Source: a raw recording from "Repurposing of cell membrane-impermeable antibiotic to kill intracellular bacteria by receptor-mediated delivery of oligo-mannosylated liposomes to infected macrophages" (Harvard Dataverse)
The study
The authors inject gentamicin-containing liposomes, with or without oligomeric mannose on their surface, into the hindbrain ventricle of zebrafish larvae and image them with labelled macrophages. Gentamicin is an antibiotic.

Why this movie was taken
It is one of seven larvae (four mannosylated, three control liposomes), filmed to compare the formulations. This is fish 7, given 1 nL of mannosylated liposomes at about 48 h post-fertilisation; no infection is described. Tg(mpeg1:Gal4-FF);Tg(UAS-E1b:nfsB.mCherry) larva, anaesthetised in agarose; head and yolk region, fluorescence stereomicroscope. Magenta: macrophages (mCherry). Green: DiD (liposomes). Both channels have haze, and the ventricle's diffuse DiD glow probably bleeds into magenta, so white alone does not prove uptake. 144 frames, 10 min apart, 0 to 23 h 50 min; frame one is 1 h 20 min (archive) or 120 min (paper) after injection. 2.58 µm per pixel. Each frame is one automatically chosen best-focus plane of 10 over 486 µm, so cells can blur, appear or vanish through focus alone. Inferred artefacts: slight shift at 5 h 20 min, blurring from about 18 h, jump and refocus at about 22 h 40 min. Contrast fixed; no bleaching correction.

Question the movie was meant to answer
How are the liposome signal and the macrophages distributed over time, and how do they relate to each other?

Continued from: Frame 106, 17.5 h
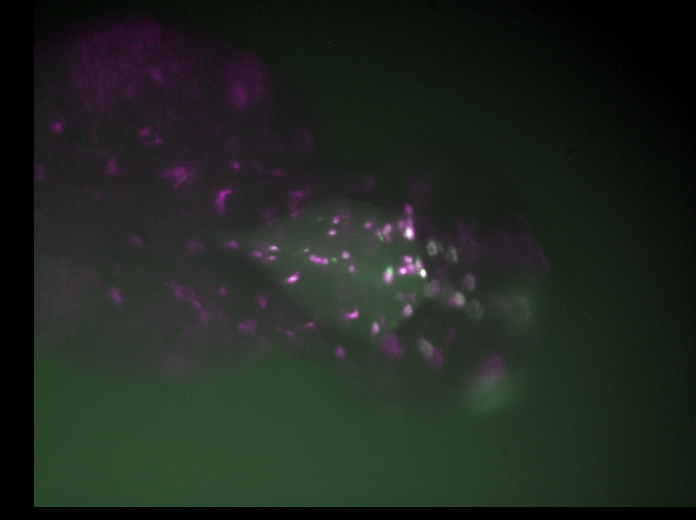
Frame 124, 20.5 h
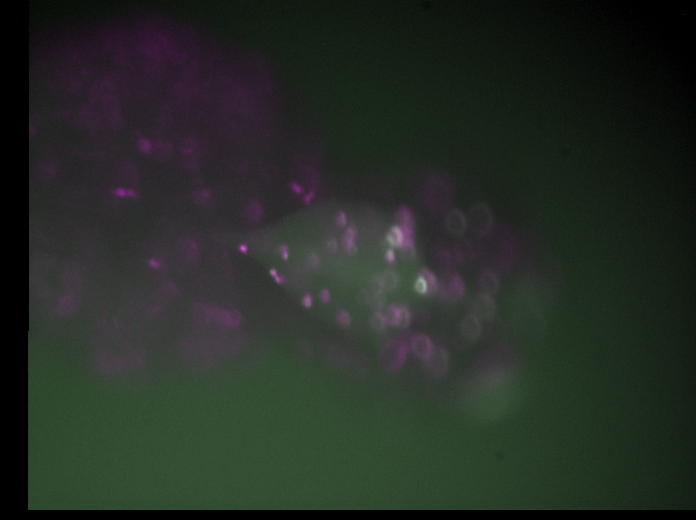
Macrophages are redistributing within the ventricle. Some now line its rear margin on the lateral-corner side, while cargo-rich bodies stay near the front. The midline chain shifted rearward by 18.0 h and then broke up. By 19.0 h compact macrophages lay along this margin and near the spinal end, where several have remained. Their mixed signal, with a pale spot in one at about 19.5–20.0 h, hints that loaded cells are spreading cargo backward, though focus now favours this region and may exaggerate the build-up.

Near the lateral corner, an mCherry-rich macrophage rounded up while a pale, DiD-positive body approached it. The two closed roughly 60 µm within ten minutes and were almost touching by 17.7 h. They were in contact at 18.0 h, lay some 60 µm apart again at 18.3 h and met once more by 18.5 h, so these encounters are repeated and brief rather than one lasting contact. Both bodies moving suggests two crawling cells, one already loaded.

The DiD-rich body at the apex and the bright group on the opposite anterior wall stayed nearby, so no further large-scale dispersal of this cargo is evident. Loss of sharp midline DiD-only puncta and sparser outer macrophages probably reflects defocus, not clearance or departure. Diffuse DiD persists.

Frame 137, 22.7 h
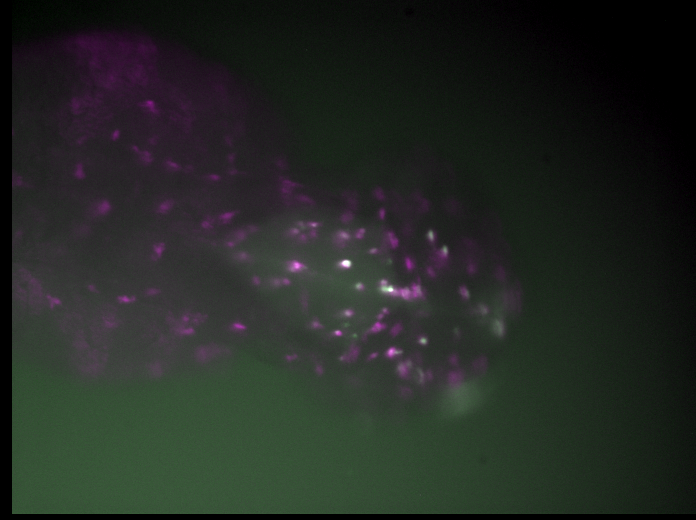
Macrophages remain numerous in the head and over the yolk, with cargo still held in discrete bodies. Their apparent thinning before 22.3 h was defocus: once focus returned, many small, often elongated mCherry-positive cells reappeared, too abruptly for recruitment. Most over the yolk show no obvious DiD, so export there is not evident.

The bright anterior-wall group drew into one body that wandered back and forth by tens of micrometres beside a nearly still apical body. By 22.2 h it had moved roughly 60 µm toward the level of the midline, but it had given back much of this by 22.5 h. Movement relative to its neighbour favours crawling carriers over whole-head drift, although heavy blur makes its position uncertain and no steady transport is shown. Probably the same two bodies now appear as compact spots, strong in both signals. DiD-rich bodies also persist beyond the apex, and almost purely DiD-positive puncta remain near the lateral-corner side, so some cargo is probably still uncaptured.

The rear-margin build-up I described no longer stands out; it was at least partly focus-dependent. Faint ventricular DiD persists, but the refocus prevents judging clearance.

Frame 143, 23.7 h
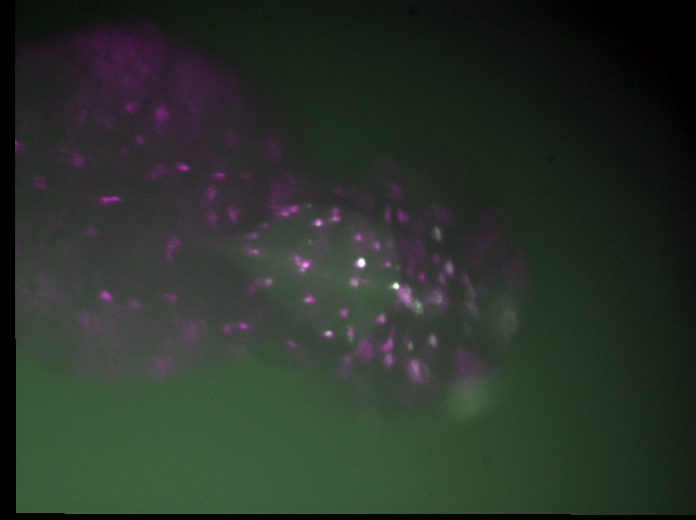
Macrophages are still repositioning concentrated cargo about a day after injection, but they have not gathered it into one place. The bright body I followed from the anterior wall first lay slightly farther from the apical body, then approached it by roughly 35 µm between 23.2 and 23.5 h (about 2 µm/min). It then slipped back a few micrometres and remains separate, over 100 µm away. This burst, measured against the apical body, fits crawling by one or a few heavily loaded macrophages better than whole-head drift.

Beyond the apex, an mCherry-dominated strand became a paler, lobed group, perhaps through cargo transfer or uptake, though focus could expose the same DiD. Elsewhere in the ventricle, many small macrophages remain spread out, and most stay mCherry-dominated, so loading is uneven. Almost purely DiD-positive puncta are now also visible along the margin opposite the lateral corner, probably uncaptured aggregates revealed by focus. Faint ventricular DiD persists, so capture still looks incomplete. Yolk macrophages show no obvious cargo.

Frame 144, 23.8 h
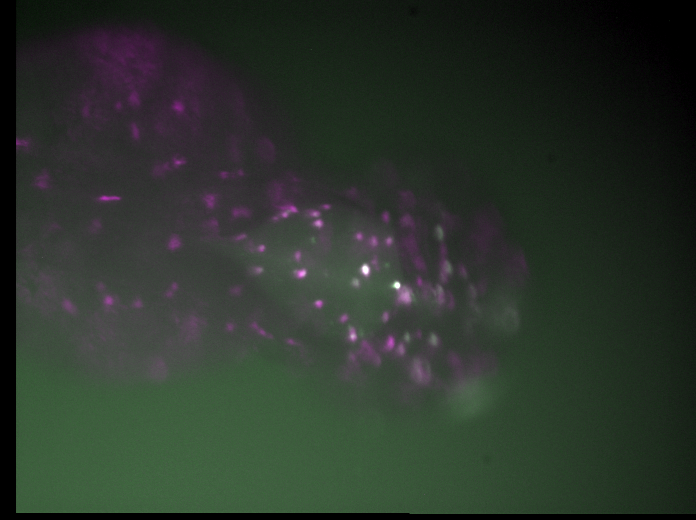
Macrophages end the movie still rearranging among themselves, with the brightest cargo drawn closer together but not merged. Over these ten minutes the bright body inside the ventricle resumed its approach, closing by about 15–20 µm on a nearly motionless apical body and leaving some 90 µm between them. The slip back reported at 23.7 h was therefore only a pause, and this stop-and-go advance fits crawling by one or a few loaded cells. Near mid-ventricle, a tight macrophage cluster parted into two bodies about 35 µm apart, so contact is again temporary.

Beyond the apex, the pale lobed group now looks like one compact body and its DiD-rich end has disappeared, through contraction or defocus. This leaves my suggestion of cargo transfer there unsupported. A DiD-only punctum persists inside the ventricle, and faint diffuse DiD remains.

Overall, a few bodies, probably macrophages, hold concentrated cargo, while many others in the ventricle and over the yolk stay mCherry-dominated. Capture looks uneven and incomplete, and this fish alone cannot show what mannose contributed.

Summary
Zebrafish macrophages crawl through tissue and engulf particles; here they met DiD-labelled liposomes in the hindbrain ventricle. At 0.0 h most DiD was spread through the ventricular fluid, with compact deposits anteriorly and macrophages already nearby. From 1.0 to 2.7 h macrophages gathered along both ventricle margins. By 4.5–5.5 h many lay within its outline, some with strong DiD, DiD-rich bodies packed the anterior apex, and the DiD in compact bodies had roughly doubled. Meanwhile the glow in the midbrain and forebrain spaces weakened strongly, before that in the hindbrain. From 7 to 9.3 h DiD-rich bodies took independent, sometimes opposite paths at a few micrometres per minute, as expected of crawling carriers. A large complex grew on the anterior wall around 11.3–11.7 h, shifted by 12.8 h, loosened from about 14.0 h and separated by 15.0 h, so it was probably several cells sharing cargo. DiD-rich bodies lay just beyond the apex from about 4.7 h, some 130 µm beyond it by 10.2 h, and scattered up to nearly 200 µm away by 17.5 h. At 23.8 h a few bodies held concentrated cargo, many macrophages remained mCherry-dominated, and the diffuse ventricular glow was faint. Blurring from about 18 h limits the late account.

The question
The movie answers this partly. DiD changed from mainly diffuse (0.0 h) to discrete bodies concentrated near the anterior ventricle (5.5, 9.3 and 14.5 h), with some beyond the apex. The hindbrain glow, measured against neighbouring tissue, fell by about a tenth by 5.5 h and by more than half by 17.5 h, while the general haze did not fall. Bleaching was not corrected and may contribute, so this is not a clearance rate; the earlier fading of the forward spaces suggests that bleaching is not the whole cause. Macrophages became spread through the ventricle's outline, though the number of distinct mCherry bodies there rose only modestly (from about two dozen to about thirty), and they were associated with much, but not all, of this cargo. Mixed-signal bodies moving independently (7.0–9.3 h and 23.2–23.8 h) make uptake probable. DiD-only puncta and mCherry-dominated cells in the same frames show that association was uneven. Best-focus single planes cannot prove internalisation, depth or exact cell counts. The effect of mannose cannot be judged from this larva: two larvae given control liposomes also show macrophages in the hindbrain ventricle, mixed-signal bodies and a fading fluid signal.

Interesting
1. DiD-rich bodies with weak mCherry lay beyond the apex from 4.7 h and spread there most widely after 15.5 h. They could be loaded macrophages with poor reporter expression, since UAS transgenes can be silenced, or other phagocytes, or free aggregates. Fluid moves mainly the other way, into the hindbrain, in other larvae of 51–54 h (PMC4915066), which favours cells. Dispersal is fairly certain; carrier identity is not. Confocal imaging with an independent macrophage marker and a neutrophil marker would test this.

2. Loading looks very unequal: a few bodies hold intense DiD while nearby macrophages show little, and some contacts left DiD-only puncta behind (12.0–14.5 h). Early arrivals may monopolise cargo, or subsets may differ in receptors. I am moderately confident of the pattern, not its cause. Tracking photoconverted macrophages in 3D and blocking mannose receptors would help.

3. Clusters repeatedly assembled and separated, notably on the anterior wall (11.3–15.0 h) and in a pair near the lateral corner (17.7–18.5 h). Macrophages may share cargo or compete for it. Regrouping is well supported; transfer is speculative. High-resolution imaging with membrane and endosome reporters, plus macrophages in two colours, could detect transfer.

